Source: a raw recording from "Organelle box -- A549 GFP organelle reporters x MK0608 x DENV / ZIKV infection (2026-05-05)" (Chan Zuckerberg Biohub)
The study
Live A549 human lung adenocarcinoma cells carry one GFP organelle marker and one mCherry virus reporter. Wells get the replication inhibitor MK-0608 or its solvent DMSO, with or without DENV or ZIKV, and are imaged every 6 h on a spinning-disk confocal.

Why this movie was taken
It is one of 16 fields of well D2, uninfected with DMSO, a control without virus or drug; fields may overlap and are not independent replicates. Nobody chose it for what it shows. Top left: GFP-G3BP1, a stress granule marker (maximum projection, possibly not the cells' whole depth). Top right: label-free phase, one plane. Bottom left: mCherry pAL40, a DENV infection sensor; from general knowledge, such sensors sit in the endoplasmic reticulum and move into the nucleus once cut by viral protease. Bottom right: merge, GFP green, mCherry magenta. Four frames, at 0, 6, 12 and 18 h after the first; 0.353 µm per pixel. Cells can move, divide or detach unseen between frames. Fixed contrast, gamma 0.7; brightest parts can saturate. No correction for bleaching, drift or focus.

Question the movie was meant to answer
Without virus or drug, how are G3BP1 and the sensor distributed, and do they, or the cells' shape and number, change over 18 h?

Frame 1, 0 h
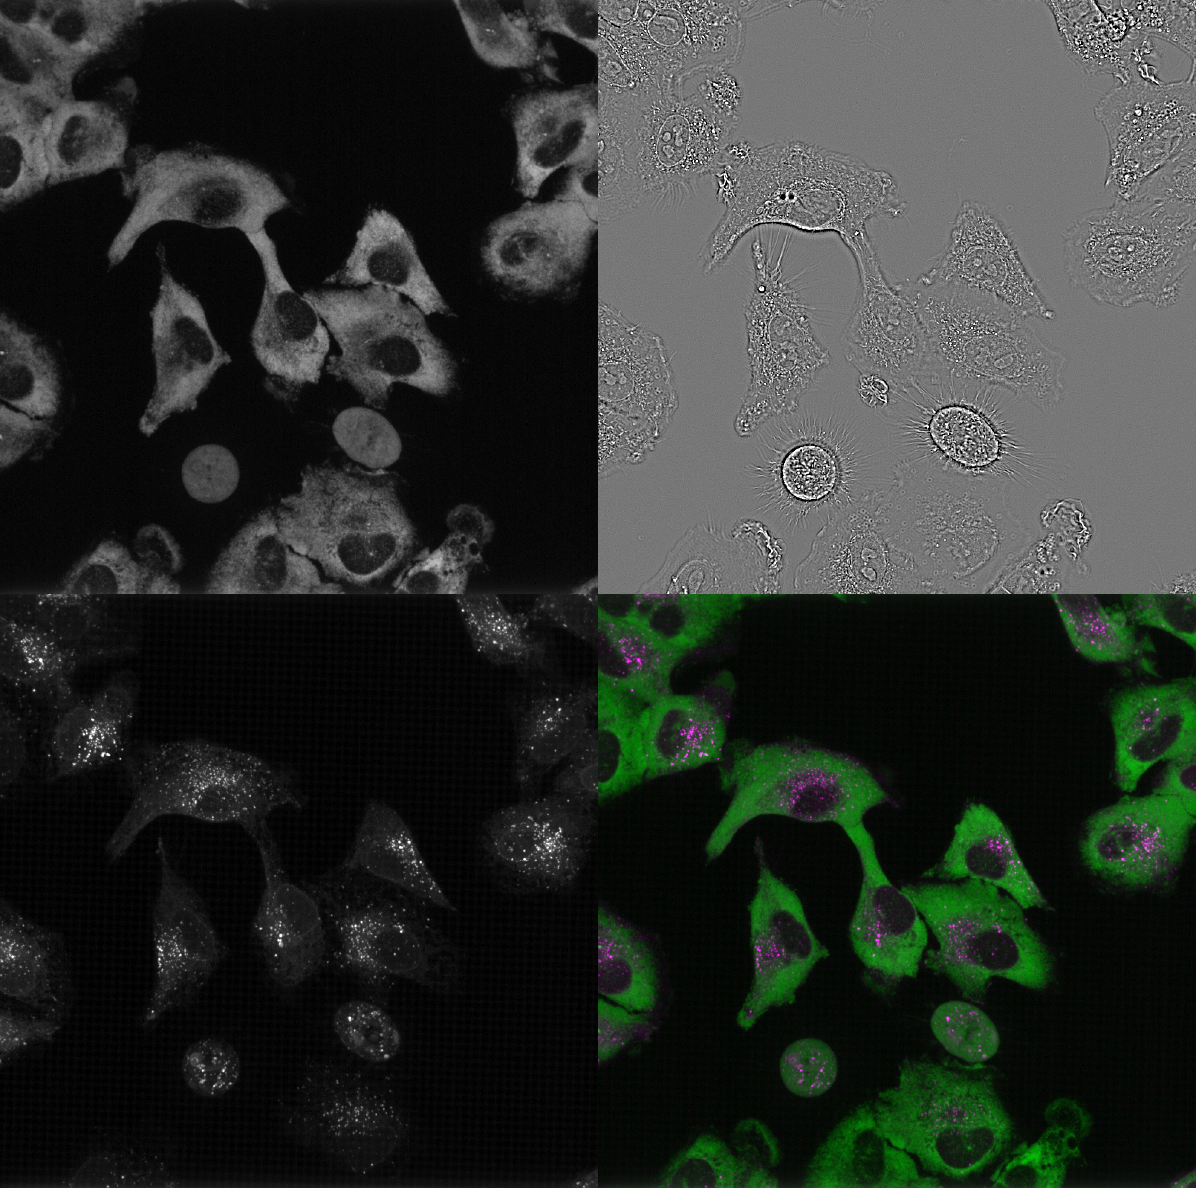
These A549 epithelial cells are growing below confluence without virus or drug, covering about 40% of the field, so they give the baseline for two reporters. G3BP1 is an RNA-binding protein that normally stays dissolved in the cytoplasm. When stress stalls translation, it condenses with the released mRNA into stress granules, a response that dengue and Zika viruses suppress [PMC5225315]. The mCherry sensor should stay out of the nucleus unless viral protease cuts it.

The cells now look largely unstressed: G3BP1 fills the cytoplasm smoothly and is low in the nucleus, with no widespread granules. The sensor gives a faint cytoplasmic haze plus bright puncta clustered beside most nuclei, and no nucleus is strongly filled. Puncta are not what an even ER network would give; they are probably sensor in lysosomes, where mCherry keeps fluorescing [PMC3931630], though aggregates are possible.

Most cells are spread or elongated, and two are linked by a thick cytoplasmic arm. Two others have rounded up, held by radiating retraction fibres. In them G3BP1 spans the cell without a round nuclear gap and the sensor puncta are scattered, which fits mitosis after nuclear envelope breakdown. The oval one also has a dim G3BP1 band across its middle, probably chromosomes on a metaphase plate displacing cytoplasm. Chromosomes are unlabelled, and the other cell shows no clear band, so it could be at an earlier stage or seen from another angle. The next frames test whether they divide and whether both distributions hold.

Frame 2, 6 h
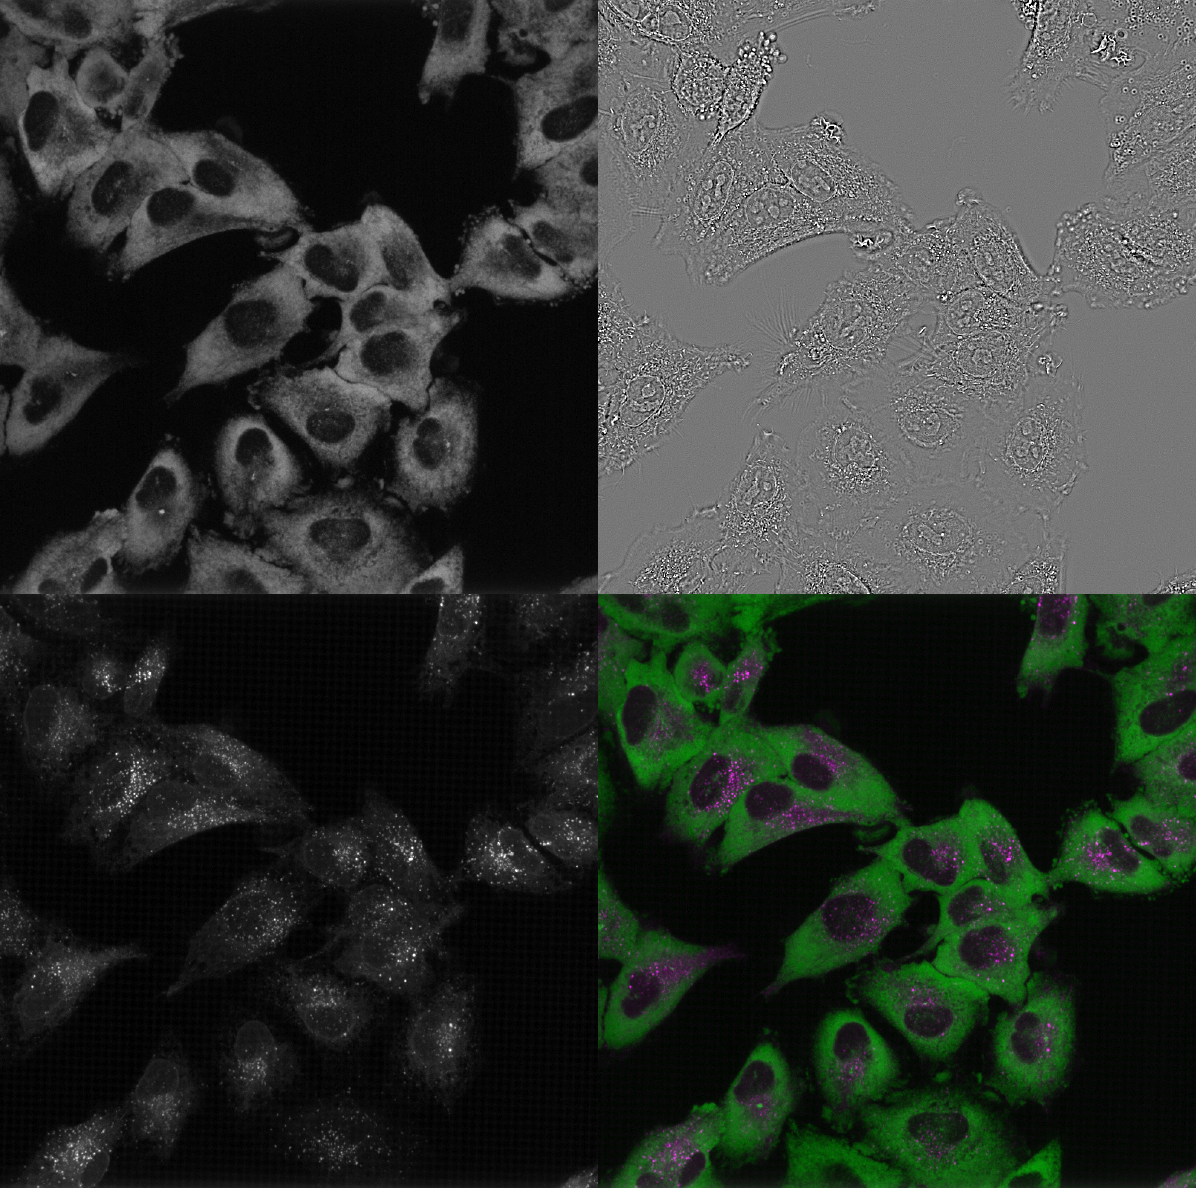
The culture is proliferating and closing up, as expected of unstressed A549 cells; cell cover has risen from about 40% to 55% of the field. Both rounded cells are gone, and four compact, spread cells with clear nuclei now lie where they were. This favours the mitotic reading: they probably divided, and the daughters rebuilt their nuclear envelopes, excluded G3BP1 again and re-spread. Divisions and lineages fall within the 6 h gap, so migration could supply some of these cells.

Two adjoining cells now occupy the area behind the arched edge previously held by one cell, which could be another division. Beside them, two small, thick, granular cells have appeared at the gap's margin, one studded with blebs and neither showing a sharp nuclear gap. They are probably recent daughters still flattening out; cells pulling in or injured would look similar. Smaller blebs line other free edges. The thick arm is gone, and the central cells have gathered into a contacting group, so movement is reshaping the layer as well.

G3BP1 remains diffuse and cytoplasmic. A few cells carry one or two small bright foci, too sparse for a general stress granule response. The sensor keeps its juxtanuclear puncta, and its faint rims around some nuclei fit an ER and nuclear envelope pool. No nucleus fills strongly, so there is no sign of cleavage.

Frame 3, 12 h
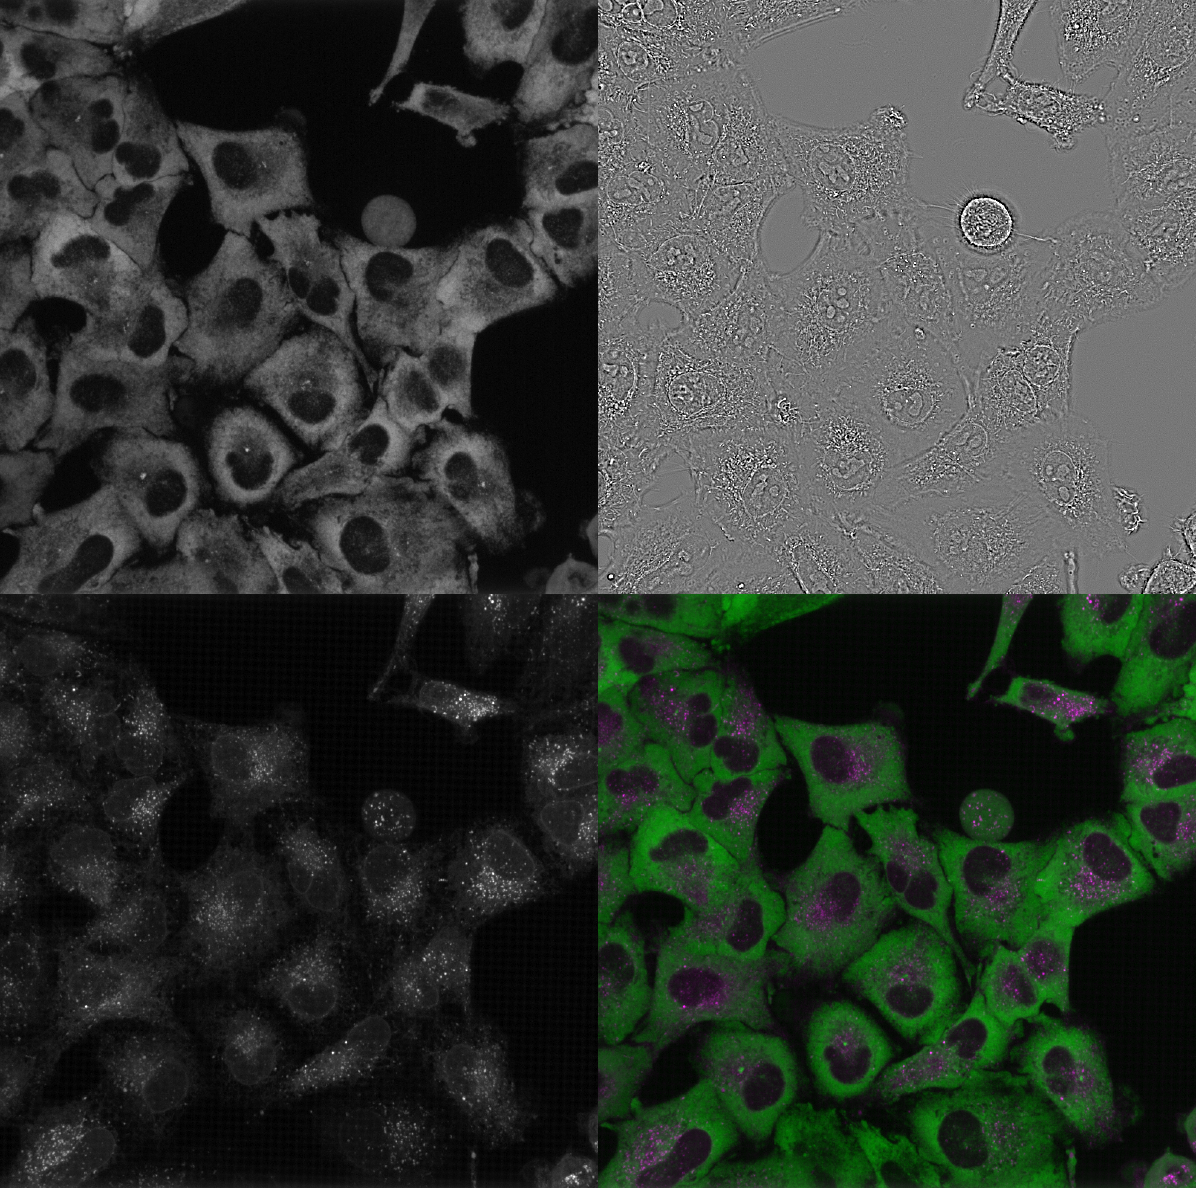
The layer is still proliferating and closing its gaps, with cells now covering about 70% of the field. More cells with clear nuclei are in view, and the space beside the central group is now mostly filled by cells in edge-to-edge contact, leaving only small holes. The two thick, blebbing cells are no longer seen; flat cells occupy their place, which fits re-spreading. Division and migration probably both contribute. One cell at the margin of the remaining gap has rounded into a smooth sphere on thin retraction fibres, with G3BP1 throughout and scattered sensor puncta, so it is another mitotic candidate, though no plate is visible in it. Two small adjoining cells at the central group's free edge could be recent daughters. One cell in the group appears to hold two unequal nuclei, as after a failed or uneven division.

G3BP1 stays diffuse and excluded from nuclei. Some cells keep a single compact focus beside the nucleus; in one it sits in the nuclear notch, near its place at 6 h, inside an area where diffuse G3BP1 is thinned. Such an area is probably rich in Golgi or centrosomal material, so the focus is more likely centrosomal or aggregated than a stress granule, which would usually be one of many scattered bodies. G3BP1 is about 15% dimmer in the cytoplasm than at 0 h, a decline already under way at 6 h, which flatter cells, dilution by growth or bleaching could explain. The sensor remains punctate and perinuclear, with no nucleus strongly filled.

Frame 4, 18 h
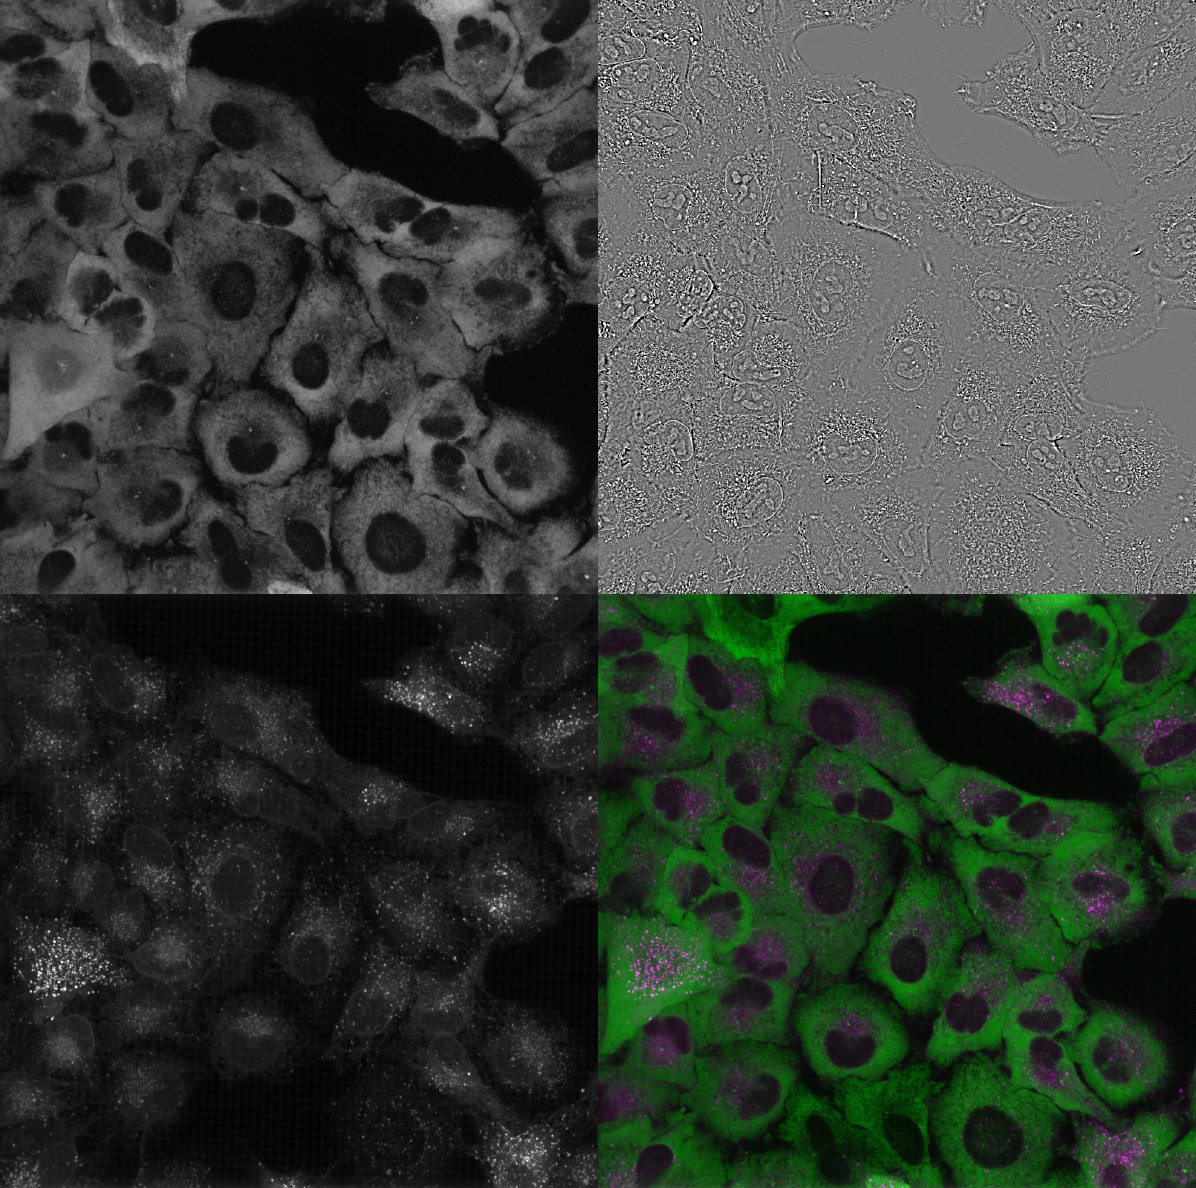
The layer is closing further, with cells spreading and dividing into the space; they now cover about 85% of the field, and two gaps remain. The larger gap has narrowed, and the isolated cell inside it now spreads against its neighbours. The rounded cell is gone; at its place, two nuclei lie side by side in spread cytoplasm along the gap's edge, with a border between them and a sensor cluster on the outer side of each. This mirrored layout suits two daughters and supports mitosis, although the 6 h gap hides the division. Another close pair of small cells with G3BP1-bright cytoplasm and lobed nuclei has appeared within the layer and could also be recent daughters.

G3BP1 remains mostly diffuse and excluded from nuclei, with sparse perinuclear foci and no widespread stress granules. Its level has barely changed since 12 h. A single focus still lies in the notch of the nucleus that held one at 12 h, probably the same cell, so that body is stable or keeps re-forming rather than marking a brief stress.

One polygonal cell is an exception: its G3BP1 is bright and its sensor puncta are dense, even over the nuclear region. There G3BP1 falls only to about 55% of the surrounding cytoplasm, against about 20% in typical nuclei. It is not rounded, so a thick or overlying cell, early mitosis or damage are all possible. Its sensor is punctate, not a smooth nuclear fill, so it gives no clear sign of cleavage. Elsewhere the sensor stays perinuclear, so the baseline largely holds while cell number rises.

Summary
Uninfected A549 cells in solvent spread, moved and probably divided until they covered about 85% of the field, from about 40% at 0 h. At first, separate cells and small groups left wide gaps, and two cells had rounded up on retraction fibres. By 6 h both were gone, with four compact spread cells near their places, and a thick, blebbing pair had appeared elsewhere. Another rounded cell at 12 h had gone by 18 h, when two side-by-side nuclei lay there. In all three, G3BP1 spanned the cell, as expected when the nuclear envelope breaks down in mitosis; one also had a dim central band like a metaphase plate, but no division was seen directly. By 18 h most cells touched, and two gaps remained.

G3BP1 stayed dispersed in the cytoplasm and low in most nuclei, with no sign of a broad stress granule response. The sensor gave a faint haze, nuclear rims and perinuclear puncta. The rims fit an ER pool; the puncta may be lysosomal. Without virus, no cell clearly showed the smooth nuclear signal that a comparable ER-anchored reporter gives after cleavage [PMC9640912].

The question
Largely answered for this field. All four frames show diffuse, cytoplasmic G3BP1 with only sparse foci, and a cytoplasmic, punctate sensor, so the main distributions held. One cell at 18 h is unexplained: G3BP1 dips only weakly over its nucleus, and sensor puncta are dense across it. Cytoplasmic G3BP1 fell gradually by about 17% over 18 h, mostly by 12 h, and sensor puncta became about a quarter dimmer and sparser while the sensor haze did not fall. Other uninfected fields, with or without MK-0608, changed in the same direction, so this is part of the baseline. Bleaching alone would be expected to dim the haze too; dilution as cells divide, flattening, turnover or focus could contribute. Cell number rose roughly twofold by eye (about 22 to 45 nuclei), and cells became more polygonal and crowded. A549 cells in other work divide about every 21 h [PMC4964947], so division probably supplied much of the rise and immigration some. Six-hour gaps cannot separate the two or reveal transient granules, and one field gives no estimate of variation between wells.

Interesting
1. Single G3BP1 foci sit beside or in the notch of some nuclei, and one notch holds a focus at 6, 12 and 18 h, probably in the same cell. They could be centrosomal material or aggregates; I am moderately confident they are not a general stress response. Pericentrin staining would test location, and arsenite or cycloheximide would test whether they behave like stress granules.

2. Sensor puncta vary strongly between cells at every time, and at 18 h a few cells stand out. This could reflect expression level or lysosomal turnover that leaves stable mCherry; confidence is moderate for turnover. LAMP1 and ER co-labelling, plus bafilomycin, would test it, and would show how much sensor remains available for cleavage.

3. Several nuclei are notched or lobed, and at 12 and 18 h a cell in the central group appears to hold two unequal nuclei. This may reflect segregation errors or failed cytokinesis in an aneuploid line; confidence is low, since overlap or folding could mimic it. A DNA and membrane label imaged every few minutes would follow their origin.

